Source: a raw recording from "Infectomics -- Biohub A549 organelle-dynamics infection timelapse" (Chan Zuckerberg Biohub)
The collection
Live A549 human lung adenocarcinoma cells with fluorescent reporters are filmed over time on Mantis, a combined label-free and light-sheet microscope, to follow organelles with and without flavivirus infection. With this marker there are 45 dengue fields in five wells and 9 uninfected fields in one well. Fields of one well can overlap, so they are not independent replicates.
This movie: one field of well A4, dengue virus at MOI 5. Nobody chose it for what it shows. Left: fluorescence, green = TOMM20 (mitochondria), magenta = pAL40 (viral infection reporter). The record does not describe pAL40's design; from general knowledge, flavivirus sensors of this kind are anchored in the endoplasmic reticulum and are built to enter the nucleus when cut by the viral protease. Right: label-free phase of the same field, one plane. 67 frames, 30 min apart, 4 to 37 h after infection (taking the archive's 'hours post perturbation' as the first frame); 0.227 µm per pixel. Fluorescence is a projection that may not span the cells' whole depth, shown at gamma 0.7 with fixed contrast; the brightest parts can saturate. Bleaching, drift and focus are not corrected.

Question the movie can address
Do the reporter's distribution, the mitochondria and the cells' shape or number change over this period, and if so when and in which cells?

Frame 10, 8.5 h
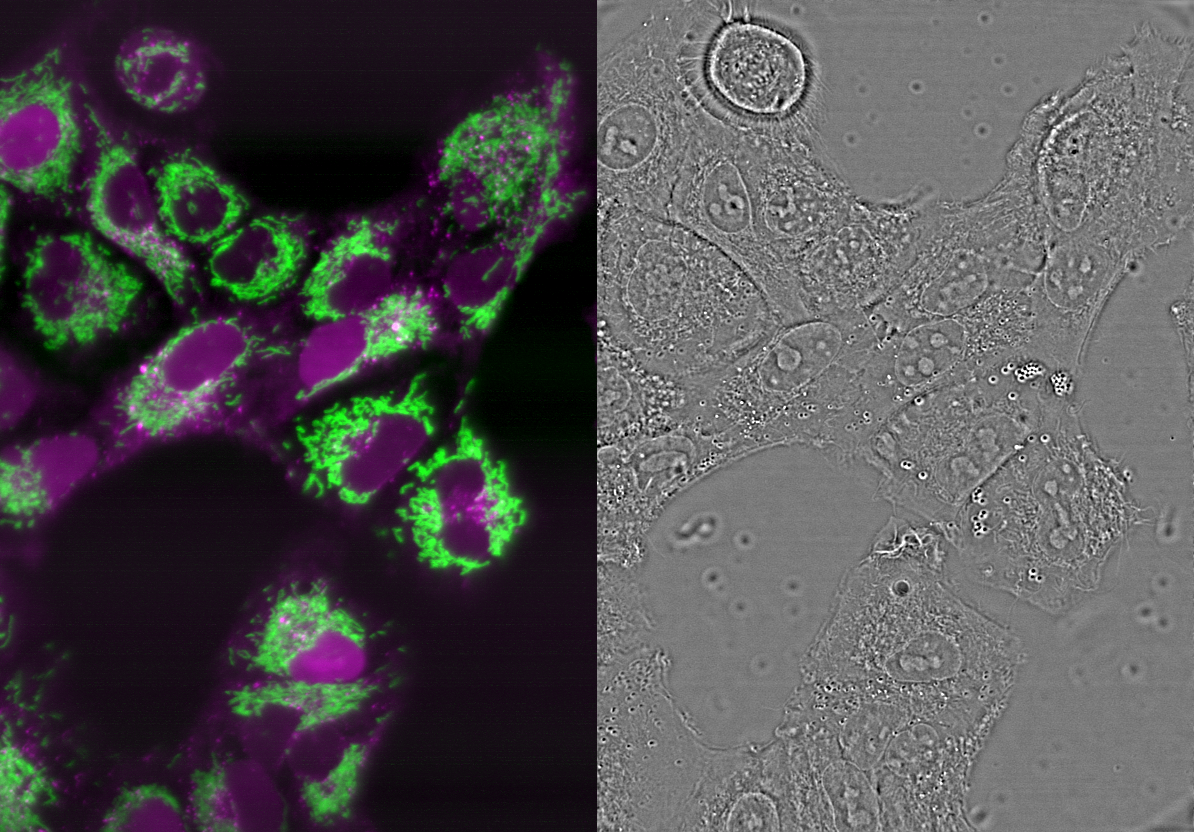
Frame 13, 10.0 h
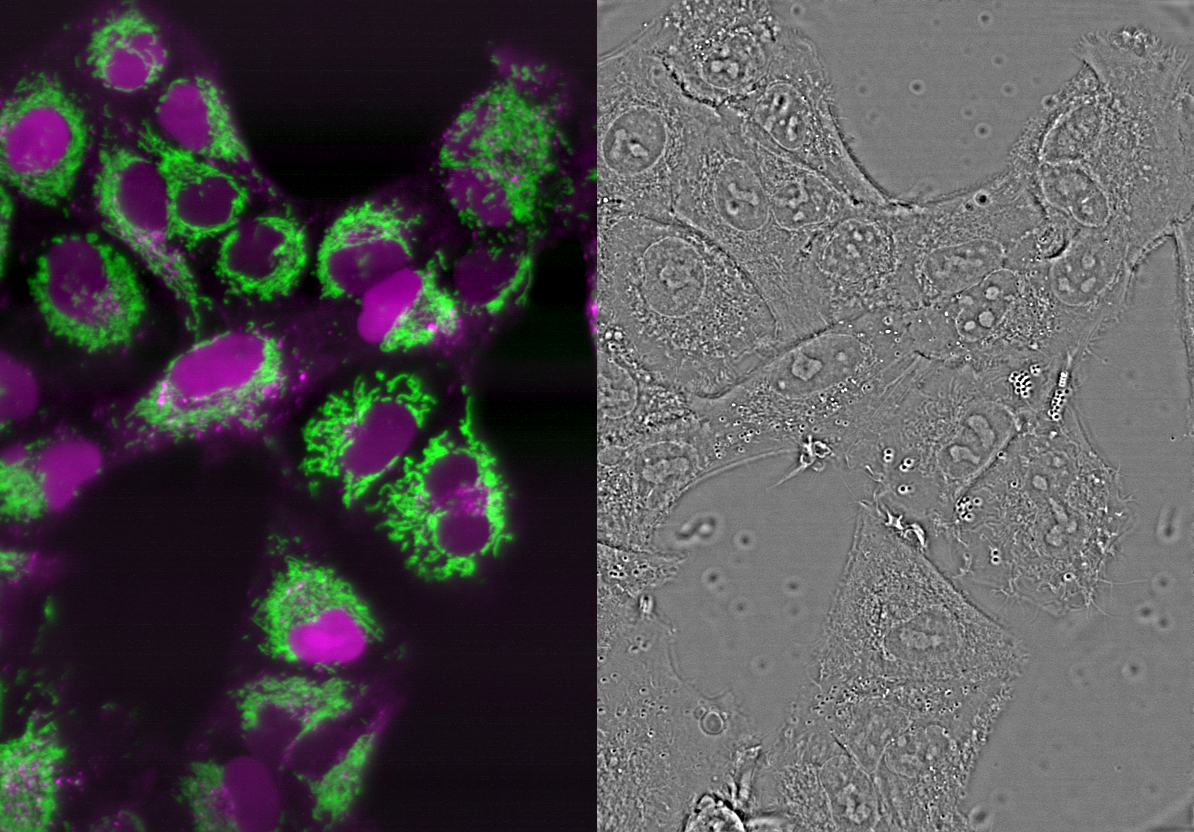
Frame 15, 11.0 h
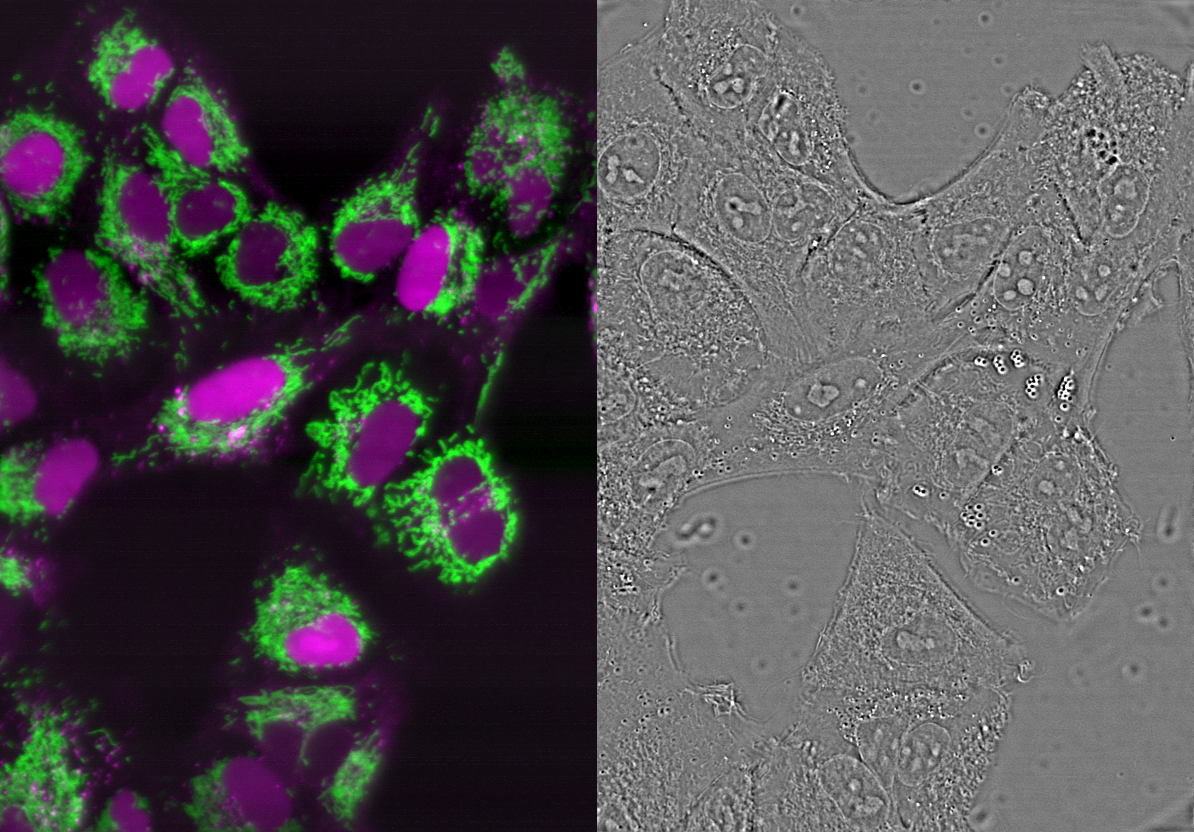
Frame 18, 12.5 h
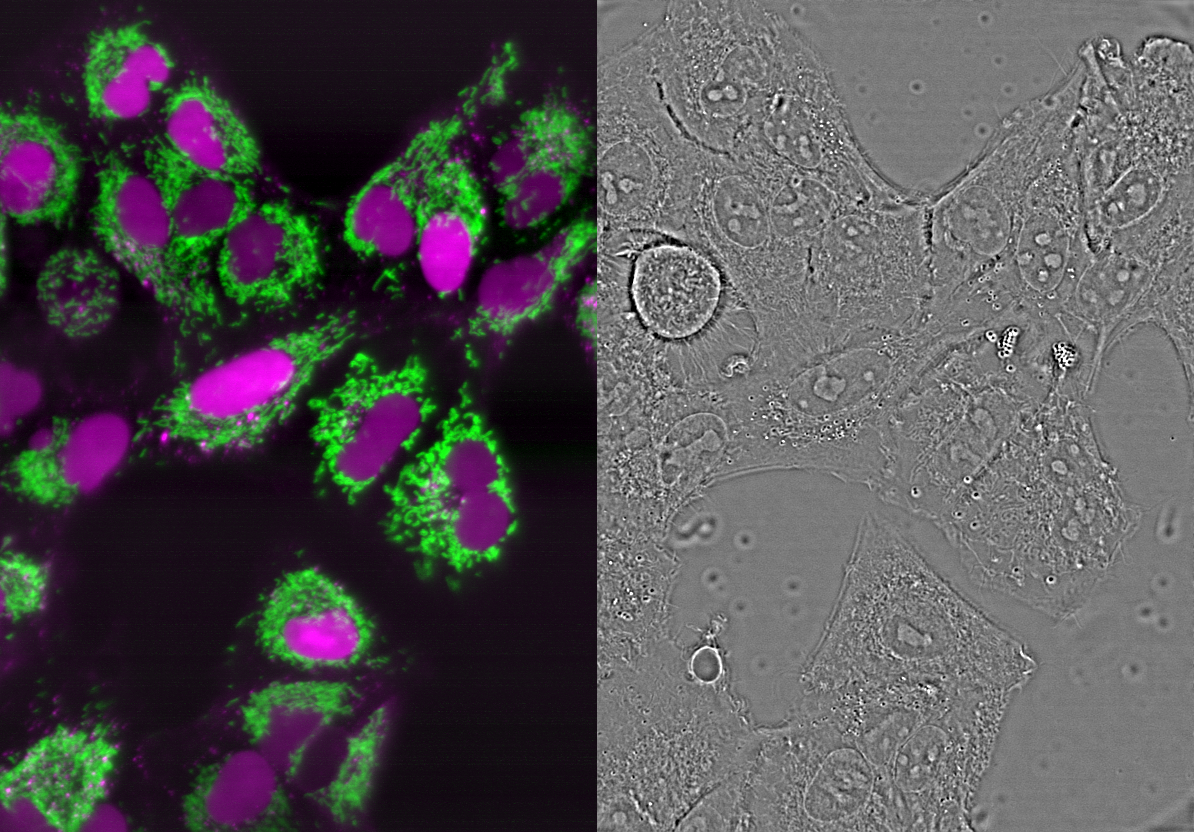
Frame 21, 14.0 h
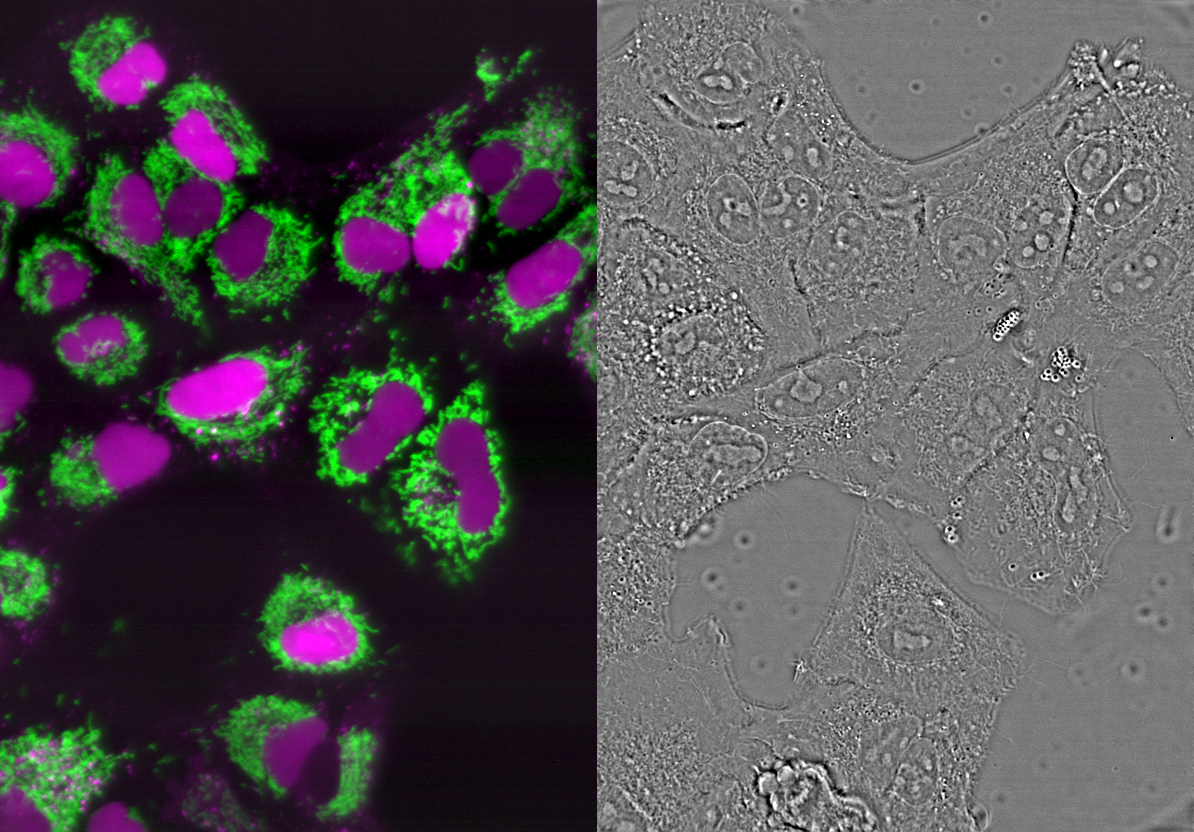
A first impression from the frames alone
Two sister cells share reporter rise, high reporter level and death within 1.5 h of each other. Seen: followed frame to frame, the two top upper-island cells appear to be the daughters of the 8.5-9.0 h division. Both gain nuclear pAL40 from about 10 h and are among the brightest nuclei at 20-24 h. Both keep tubular mitochondria, then collapse at 27.0 and 28.5 h. The earlier notes followed them separately and did not connect their origin. The second pair (7.5 h division) stays dim together for hours, but only one of those daughters is seen to die (35 h). Inference: the infection state or reporter amount may be set before division and inherited, so response and death time may be partly fixed by about 8.5 h. A shared free-edge position, or one cell's death affecting the other, could also explain it. This is one concordant pair.

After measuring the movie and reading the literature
Sister cells resemble each other; death often differs
In a dengue-exposed lung-cell movie, two daughters of one division show almost equal infection-reporter brightness and die 1.5 hours apart, but in 33 sister pairs from five movies the likeness is only moderate against equally close neighbours, and among eight pairs with a seen death only two are known to have died within about two hours of each other.

Missing tests first. Reporter amount was not measured separately from cleavage, uninfected sisters gave no number, and sister death intervals were not compared with matched non-sisters. Cause and mechanism are therefore untested.

What is seen: the first reader's facts hold. A cell at the top of the upper island is in mitosis at 8.5 h and is two cells at 9.0 h. Both daughters move pAL40 into the nucleus, half-peak at frames 14 and 16, and stay within a log difference of 0.17 to frame 45. They bleb and lose mitochondrial signal at 27.0 and 28.5 h.

Is such likeness general? In 33 sister pairs from five dengue movies, sisters are closer than the median of neighbours in 28. When each sister is compared only with its nearest non-sister, at similar distance, the count falls to 22 of 33 (median 0.14 vs 0.32, p=0.003), and B2 shows no advantage. The p values treat clustered pairs as independent. So likeness is real but moderate and partly local.

It need not be viral. Brightness combines reporter amount and cleavage. Sisters lacking visible pAL40 also come as pairs. Onset is close in the few cells timed, but four were past half-peak when tracing began.

Death is less alike. Eight sister pairs have a seen death. Four have both: 1.5, about 2, 4.5-5 and 14 h apart. Four have a survivor, at least 1.5, 2, 5 and 18 h later. Only 2 of 8 are known to fall within 2 h. In A3, sisters of equal reporter level part at frame 31: one blebs, the other is followed at every frame to 67. In this field a bright edge non-sister died 1.5 h before the first sister, and two bright cells survived. Death is not tightly fixed by inheritance; a loose correlation is not excluded.

Could the display make it? Projection, gamma and saturation cannot create the mitosis or the blebbing, seen in phase as well. Saturation (up to 37% of one nucleus near peak) could compress the difference between bright sisters, and projection adds overlap; both affect non-sisters too. Half-hour sampling limits each death to about 0.5 h.

Sister reporter correlation is known (PMC6418128), as is sister correlation in drug-induced death time (PMC6303304). Eight searches found no dengue report; no paper accompanies the record. This is a confirmed observation of a known kind, most likely resting on inherited reporter, with the death match probably incidental.

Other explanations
1. Infection state set before division fixes response and death: about 12%. For: early sisters match better than nearest non-sisters in 10 of 15; two close death pairs. Against: A3 sisters with equal reporter (539, 530) die at frame 31 and survive to 67, the survivor followed at every frame; B3 sisters (386, 418) die at frames 30 and 58.
2. Shared free-edge position or local conditions: about 20% for the deaths. For: an edge non-sister died at frame 44; distance matching shrinks the reporter advantage from 28 to 22 of 33. Against: in A4 dim nuclei at the same edge remain to late frames.
3. First death triggers the sister's: about 10%, untested. In A3 and B3, sisters touching the dying one lived at least 18 and 14 h more.
4. High reporter brings early death: weak; two of the brightest A4 cells survive to 37 h.
5. Artefact (identity swap, projection, saturation): under 5% for lineage and deaths, which both channels show.

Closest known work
PMC6418128 (opened, passages) is the nearest for the reporter: in mouse stem cells sister reporter levels correlate strongly after division because protein and mRNA are partitioned, then diverge; nearby non-sisters are also more alike than random cells. Same: inherited level, neighbour effect. Differs: no infection or death. PMC6303304 (opened, passages) is the nearest for death: time-to-death of leukaemia sister cells is strongly correlated after drug. Differs: drug, non-adherent cells, larger sample; our 8 pairs do not show tight agreement. PMC9640912 (opened, word search only, which returned no match even for common words, so not informative; abstract): dengue protease-dependent live reporter. PMC5697845 and PMC4461398: abstracts only, not opened. The TRAIL sister-cell paper I recalled was not available, so it is a lead only. Left as new: the description of sister pairs in dengue-exposed A549 cells, small and without a mechanism.

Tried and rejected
Automatic lineage tracking broke at mitoses and lobed nuclei, so sisters were identified by eye, unblinded, from phase and mitochondrial strips; only intensity was automated. Left out: pairs I could not follow safely or that left the field (two in A3, two in B4, two in A4), one late A4 division (29-31 h), and reporter-negative pairs in B2 and B3, which have no nuclear signal to measure. A seeming death in B2 at frame 62 was a second mitosis of one sister. Not obtained: a numerical control for uninfected sisters (nuclei exclude the reporter), a systematic death-time comparison with non-sisters, and normalisation for reporter amount. The frame-62 death of the upper A3 sister in the 2 h pair is less clear than the others. My first draft gave some B3 and B2 events as B4; corrected here against the opening checks. It also reported only the wider neighbour comparison; the distance-matched one is weaker and now leads the limits.

